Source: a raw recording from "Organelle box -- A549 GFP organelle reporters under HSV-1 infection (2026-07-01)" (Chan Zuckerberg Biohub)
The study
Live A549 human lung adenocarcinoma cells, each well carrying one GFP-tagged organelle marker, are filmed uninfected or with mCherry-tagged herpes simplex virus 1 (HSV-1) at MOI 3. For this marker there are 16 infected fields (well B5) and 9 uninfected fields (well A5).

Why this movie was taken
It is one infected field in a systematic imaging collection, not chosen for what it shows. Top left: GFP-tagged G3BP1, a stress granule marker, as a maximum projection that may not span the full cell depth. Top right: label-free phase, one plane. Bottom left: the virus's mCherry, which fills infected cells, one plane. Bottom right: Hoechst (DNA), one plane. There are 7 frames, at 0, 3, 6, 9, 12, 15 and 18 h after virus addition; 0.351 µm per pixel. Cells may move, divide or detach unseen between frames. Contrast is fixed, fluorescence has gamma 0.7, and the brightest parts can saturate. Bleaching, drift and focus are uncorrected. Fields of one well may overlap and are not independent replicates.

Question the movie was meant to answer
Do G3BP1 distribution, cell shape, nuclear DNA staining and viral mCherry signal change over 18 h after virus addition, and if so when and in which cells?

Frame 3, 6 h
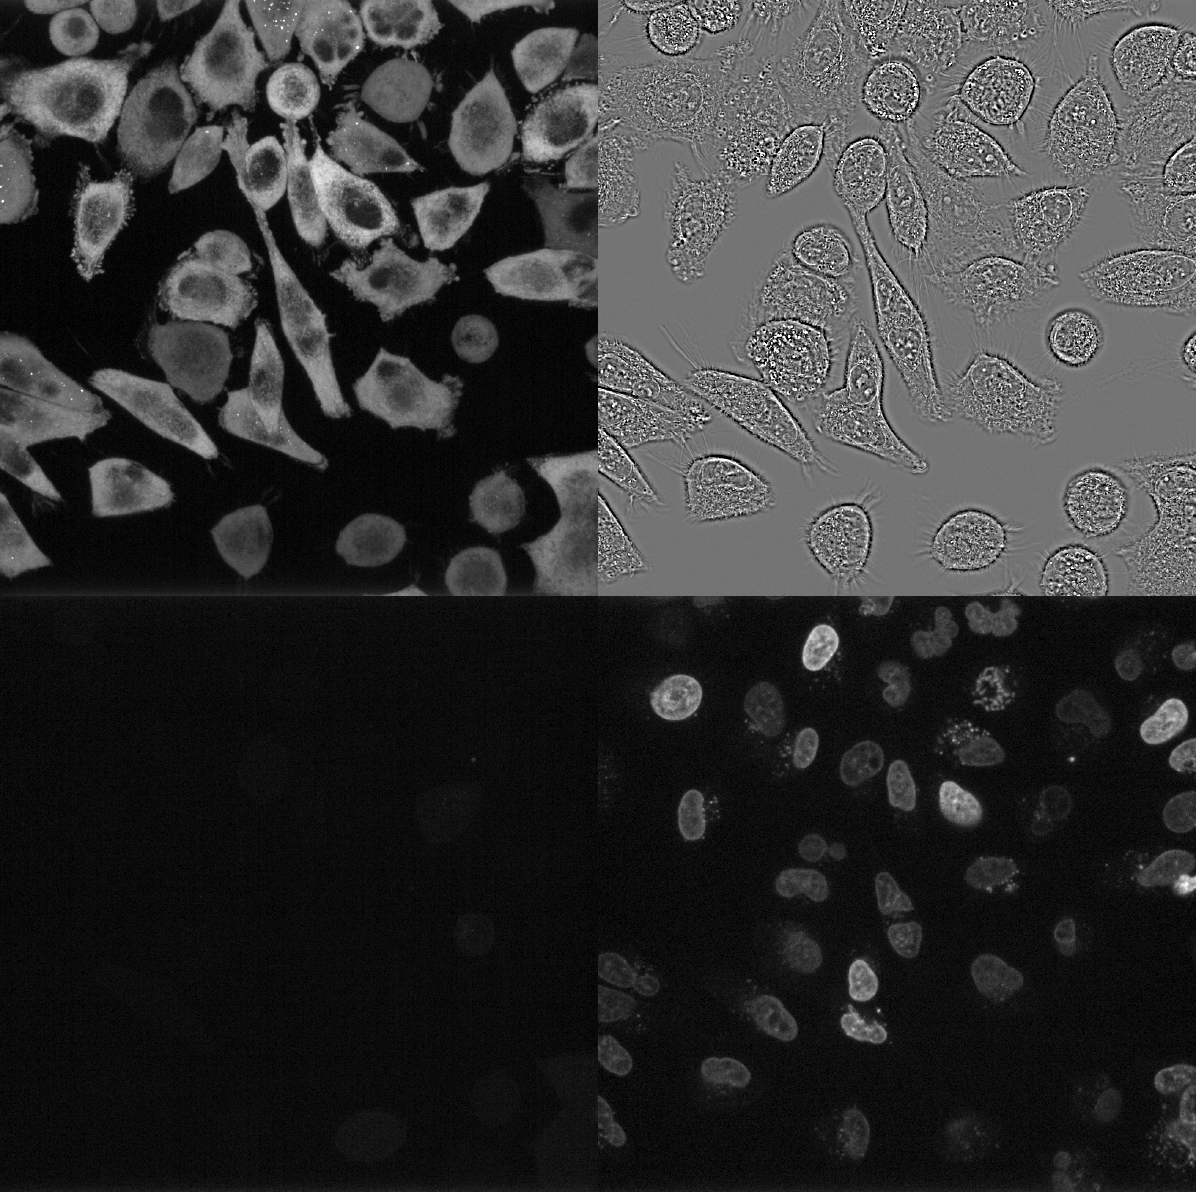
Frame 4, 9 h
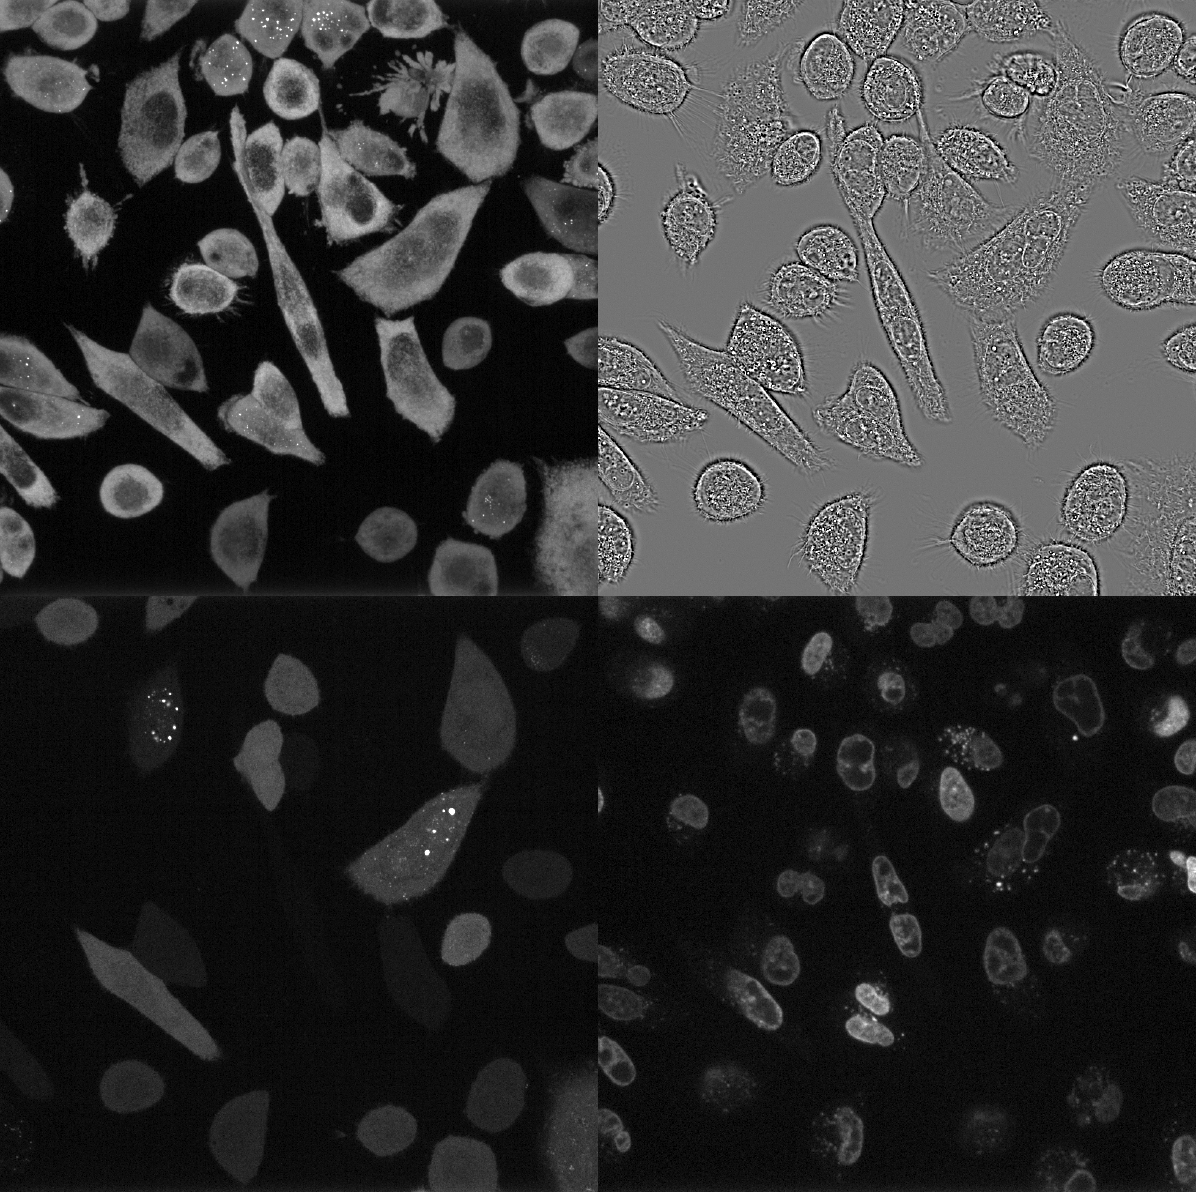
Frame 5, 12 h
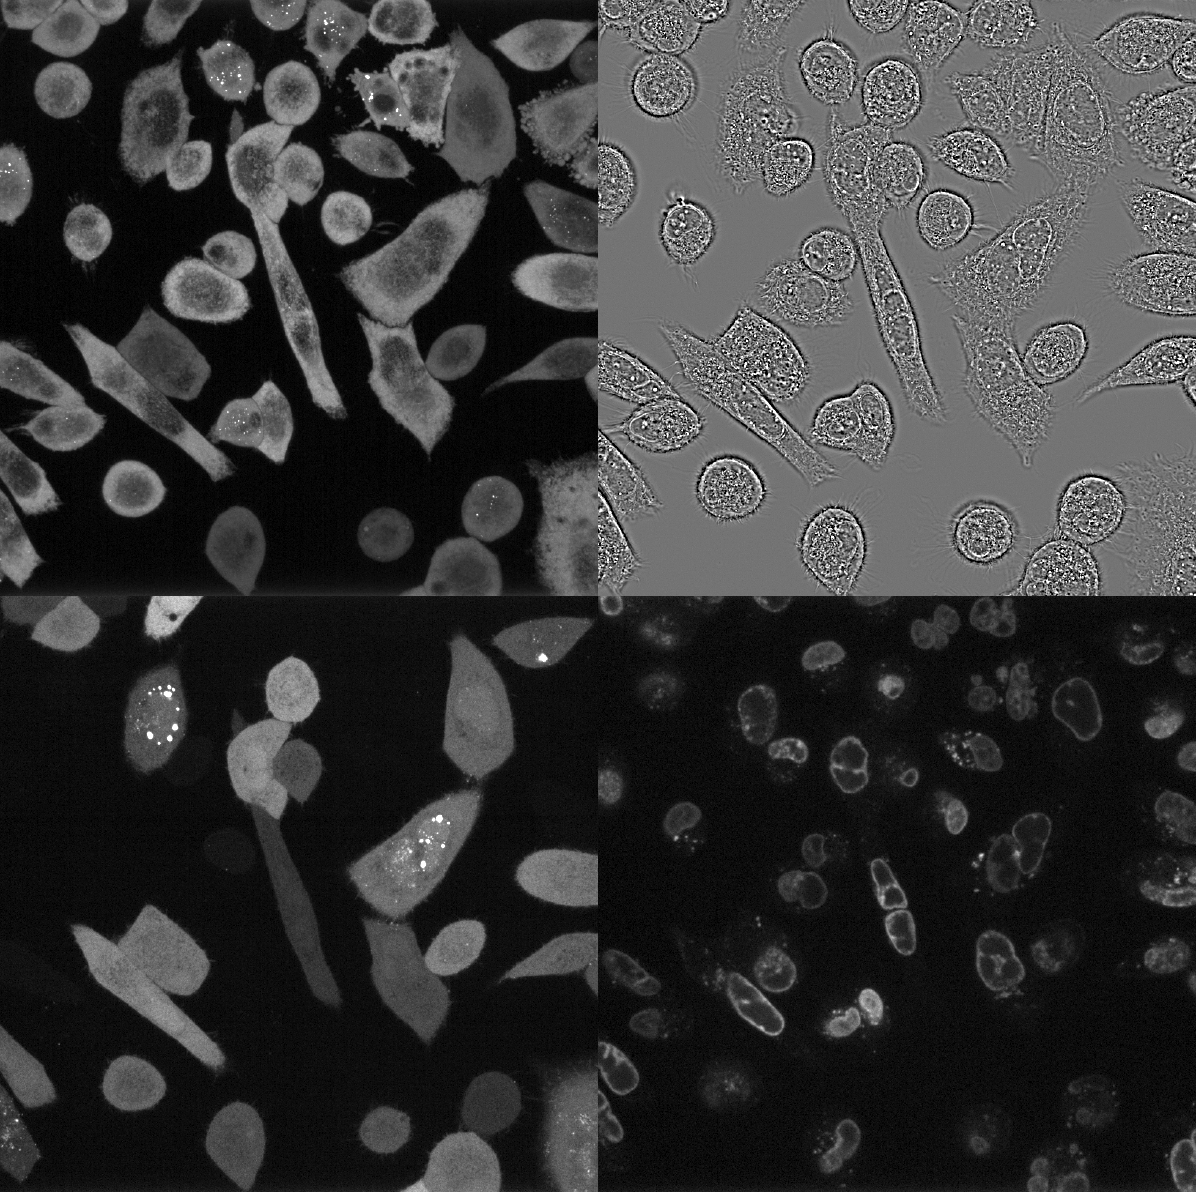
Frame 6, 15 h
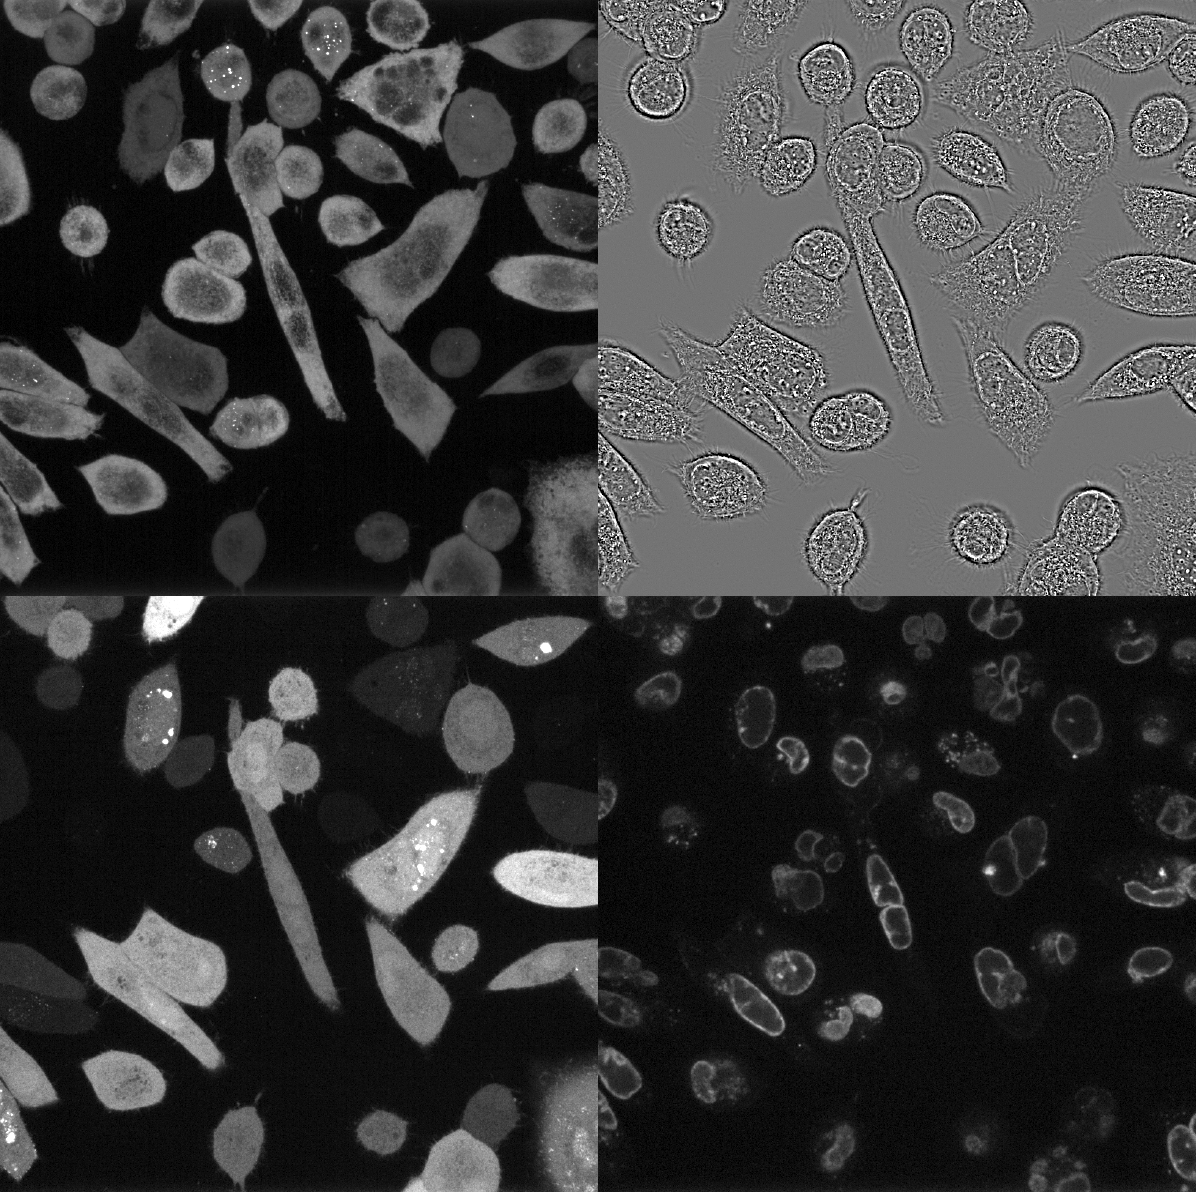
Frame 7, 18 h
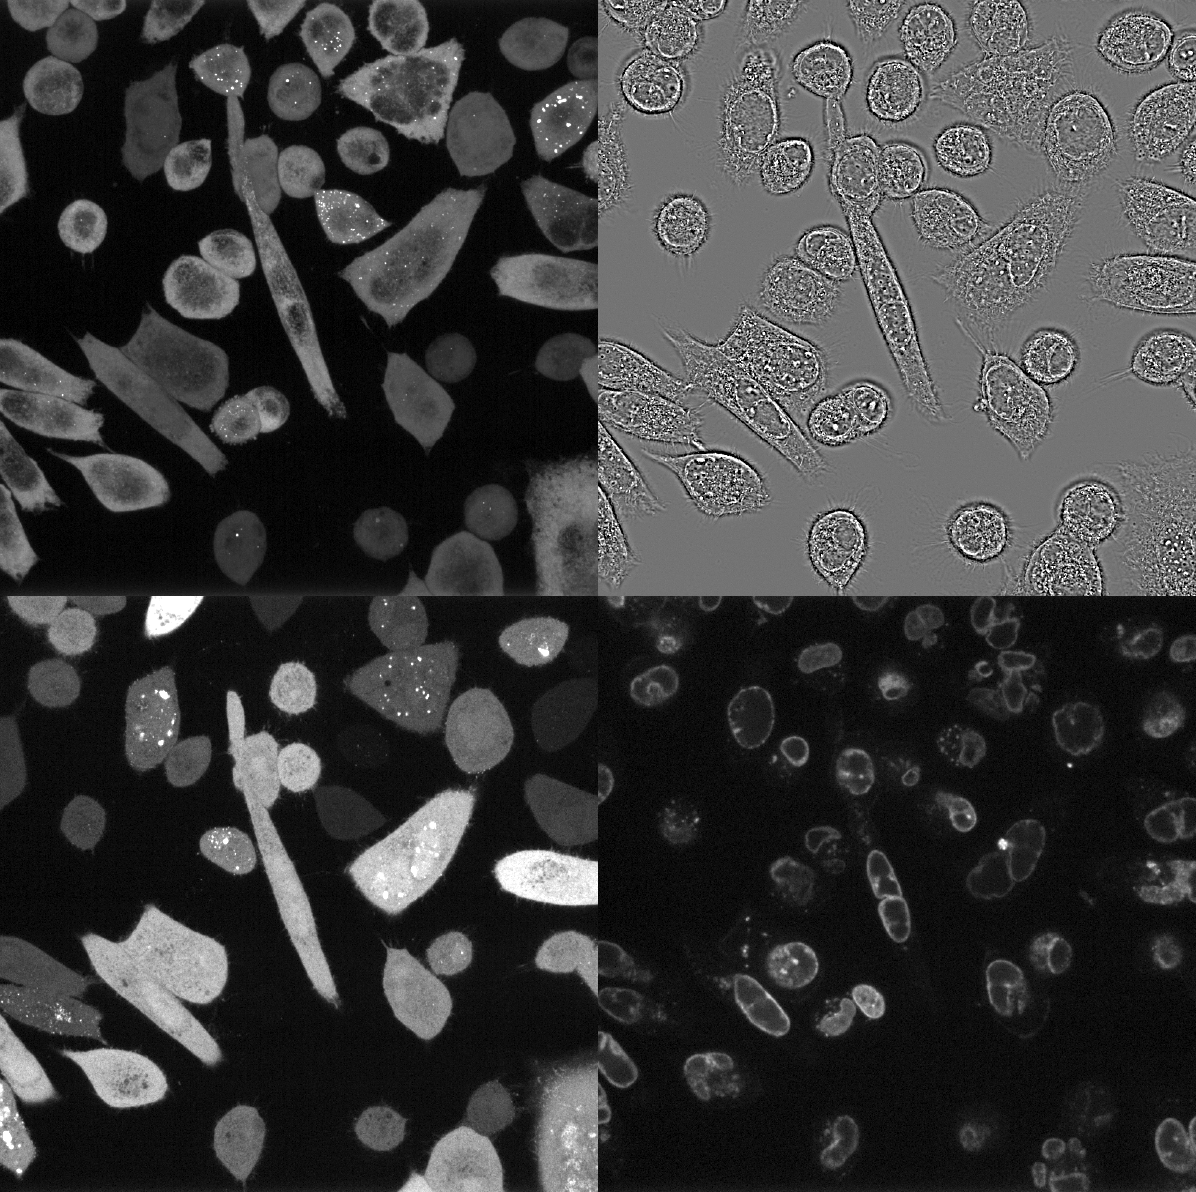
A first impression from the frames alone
Late burst of G3BP1 granules in infected cells that were smooth at 15 h. Frames: two faintly mCherry-positive cells go from smooth G3BP1 to many bright spots within one interval, and small spots appear in strongly positive cells. Established: HSV-1 proteins including ICP34.5, Us11 and vhs restrain PKR/eIF2α-driven granules. Inference: control may be incomplete or stage-dependent, or these could be non-canonical G3BP1 assemblies.

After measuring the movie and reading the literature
Stress-granule-like spots mostly precede detectable viral reporter
In herpes-exposed lung cells a stress-granule protein gathers into bright spots mainly while the viral reporter is absent or faint (at 9 h in 19 of 68 reporter-negative and 0 of 71 reporter-positive cells), and two cells seen to do this late had only just begun to show the reporter.

G3BP1 is normally spread through the cytoplasm and gathers into granules when translation stalls. The first reader saw two faintly infected cells become granular between 15 and 18 h. That is real: within their outlines bright spots go from 0 to 8 and from 0 to 17 (images), and diffuse GFP in the second falls 31% while the field falls about 7%. Two strongly positive cells gain fewer spots, 0 to 5 and 0 to 3, not explained by mCherry bleed-through.

The results do not support a general late burst. At 18 h, 14 of 130 reporter-positive cells in four infected fields had at least three spots, against 6 of 102 uninfected cells (p=0.24), and the brightest class was no different from uninfected. From 15 to 18 h spots doubled in the main field but fell or stayed flat in the other three.

The stronger pattern is earlier. At 9 h, 19 of 68 reporter-negative cells in the infected well had at least five spots, against 0 of 71 reporter-positive cells and 1 of 79 uninfected cells. Clustered spots were absent from all 14 uninfected frames; among infected fields at 0 and 3 h only one frame had any, five spots. Of 14 granular reporter-negative cells followed from 9 to 18 h, 11 became positive, so most were infected and had not failed. The two late cells, at mCherry 0.02-0.03 rising to 0.05-0.07, fit the same picture: they were just starting reporter expression.

Granular cells also became less bright by 18 h than smooth ones when followed from 9 h (medians 0.053 and 0.160, p=0.006), but not when followed from 12 h (p=0.31). A link to delay is therefore a lead only, and slow cells might simply stay longer in the granular stage.

Against strict restraint by the virus, spot density rises with time within each reporter class, and one positive cell in field B2 stays densely granular.

Seen: timing, association with reporter level, absence of clusters in two control fields. Untested: whether these are true stress granules, eIF2-alpha phosphorylation, and the viral factor. The GFP panel is a maximum projection at 3 h intervals, so brief granules are missed and spots may overlap, but neighbours in the same frame stay smooth.

No paper comes with the record. The nearest text opened, PMC4810271, says HSV-1 strains F and KOS do not accumulate stress granules whereas vhs-defective virus does so late. What is left as new is single-cell timing with a virus of unknown genotype, from one infected well.

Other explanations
1. Loss of viral control late in infection (about 10%). For: C and D gain spots; one B11 cell goes from 0 to 5 at mCherry 0.13-0.14. Against: brightest class 4 of 69 (3 or more) is no higher than uninfected 6 of 102 (p=1.0); total spots from 15 to 18 h fall or stay flat in the other three fields (54 to 24, 41 to 44, 31 to 25).
2. Non-canonical bodies such as RNase L-dependent bodies (20-25%, overlaps the main explanation as an identity question). Cannot be tested with one marker.
3. Well, medium or inoculum stress rather than infection (about 15%). Uninfected cells lack clusters, but they occupy one other well. Against: the inverse relation to mCherry inside the infected well; 11 of 14 followed granular cells turned positive.
4. Cell state: slow cells are both granular and late, without granules causing delay (compatible with the main explanation; not separable here).
5. Focus, projection or rounding artefact (under 5%). The maximum projection can superimpose or miss spots, and extreme rounding could brighten texture; it cannot easily make discrete spots in A and B while neighbours in the same frame stay smooth. mCherry bleed-through under 2%.

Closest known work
Nearest opened: PMC4810271 (passages read), a review. Stress granules are not seen to accumulate after infection with HSV-1 strains F and KOS, and spontaneous granules form late with vhs-defective strains. Same: granules in HSV-1 infection, with a virus-imposed limit. Left as new: live timing in A549 single cells, with granules mostly at or before reporter onset in a minority of cells, using a virus not stated to be mutant.
PMC6821131 (passages read): vhs-null virus triggers PKR and stress granules in restrictive cells; no live single-cell timing in the passages read.
PMC11083458 (passages read): VZV and MDV vhs induce G3BP1 and poly(A) granules on transfection, HSV-1 vhs does not; not infection.
Seen only as search openings, not opened: PMC11998503 (pseudorabies IE180 blocks granules), PMC7307175 and PMC10374626 (RNase L granules; HSV-1 single-cell heterogeneity), PMC13426940 (adenovirus granule types). PMC4248931 was not available.

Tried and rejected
Corrections to the first version: clustered spots are not zero in every 0 h infected frame (5 in B2; zero in the other three fields, and zero in all four at 3 h), and 'failed infection' is withdrawn. Single bright spots do not discriminate: uninfected frames hold 11-35 each. The 3-spot cell rule also flags 2-16% of uninfected cells and 21 of 138 infected cells at 0 h; the 5-spot rule flags 0-3% and 5 of 138.
Discarded: the first detector and watershed, which merged cells and counted texture; a script that printed nothing. Low thresholds mainly count cytoplasmic texture.
Tests run on review: cell counts by mCherry class, previous state of granular 18 h cells, fate of negative cells. Limits: automatic outlines with some splits and merges, nearest-centroid matching followed only 38 negative cells from 9 h, and p values treat cells as independent although fields share one well and may overlap.

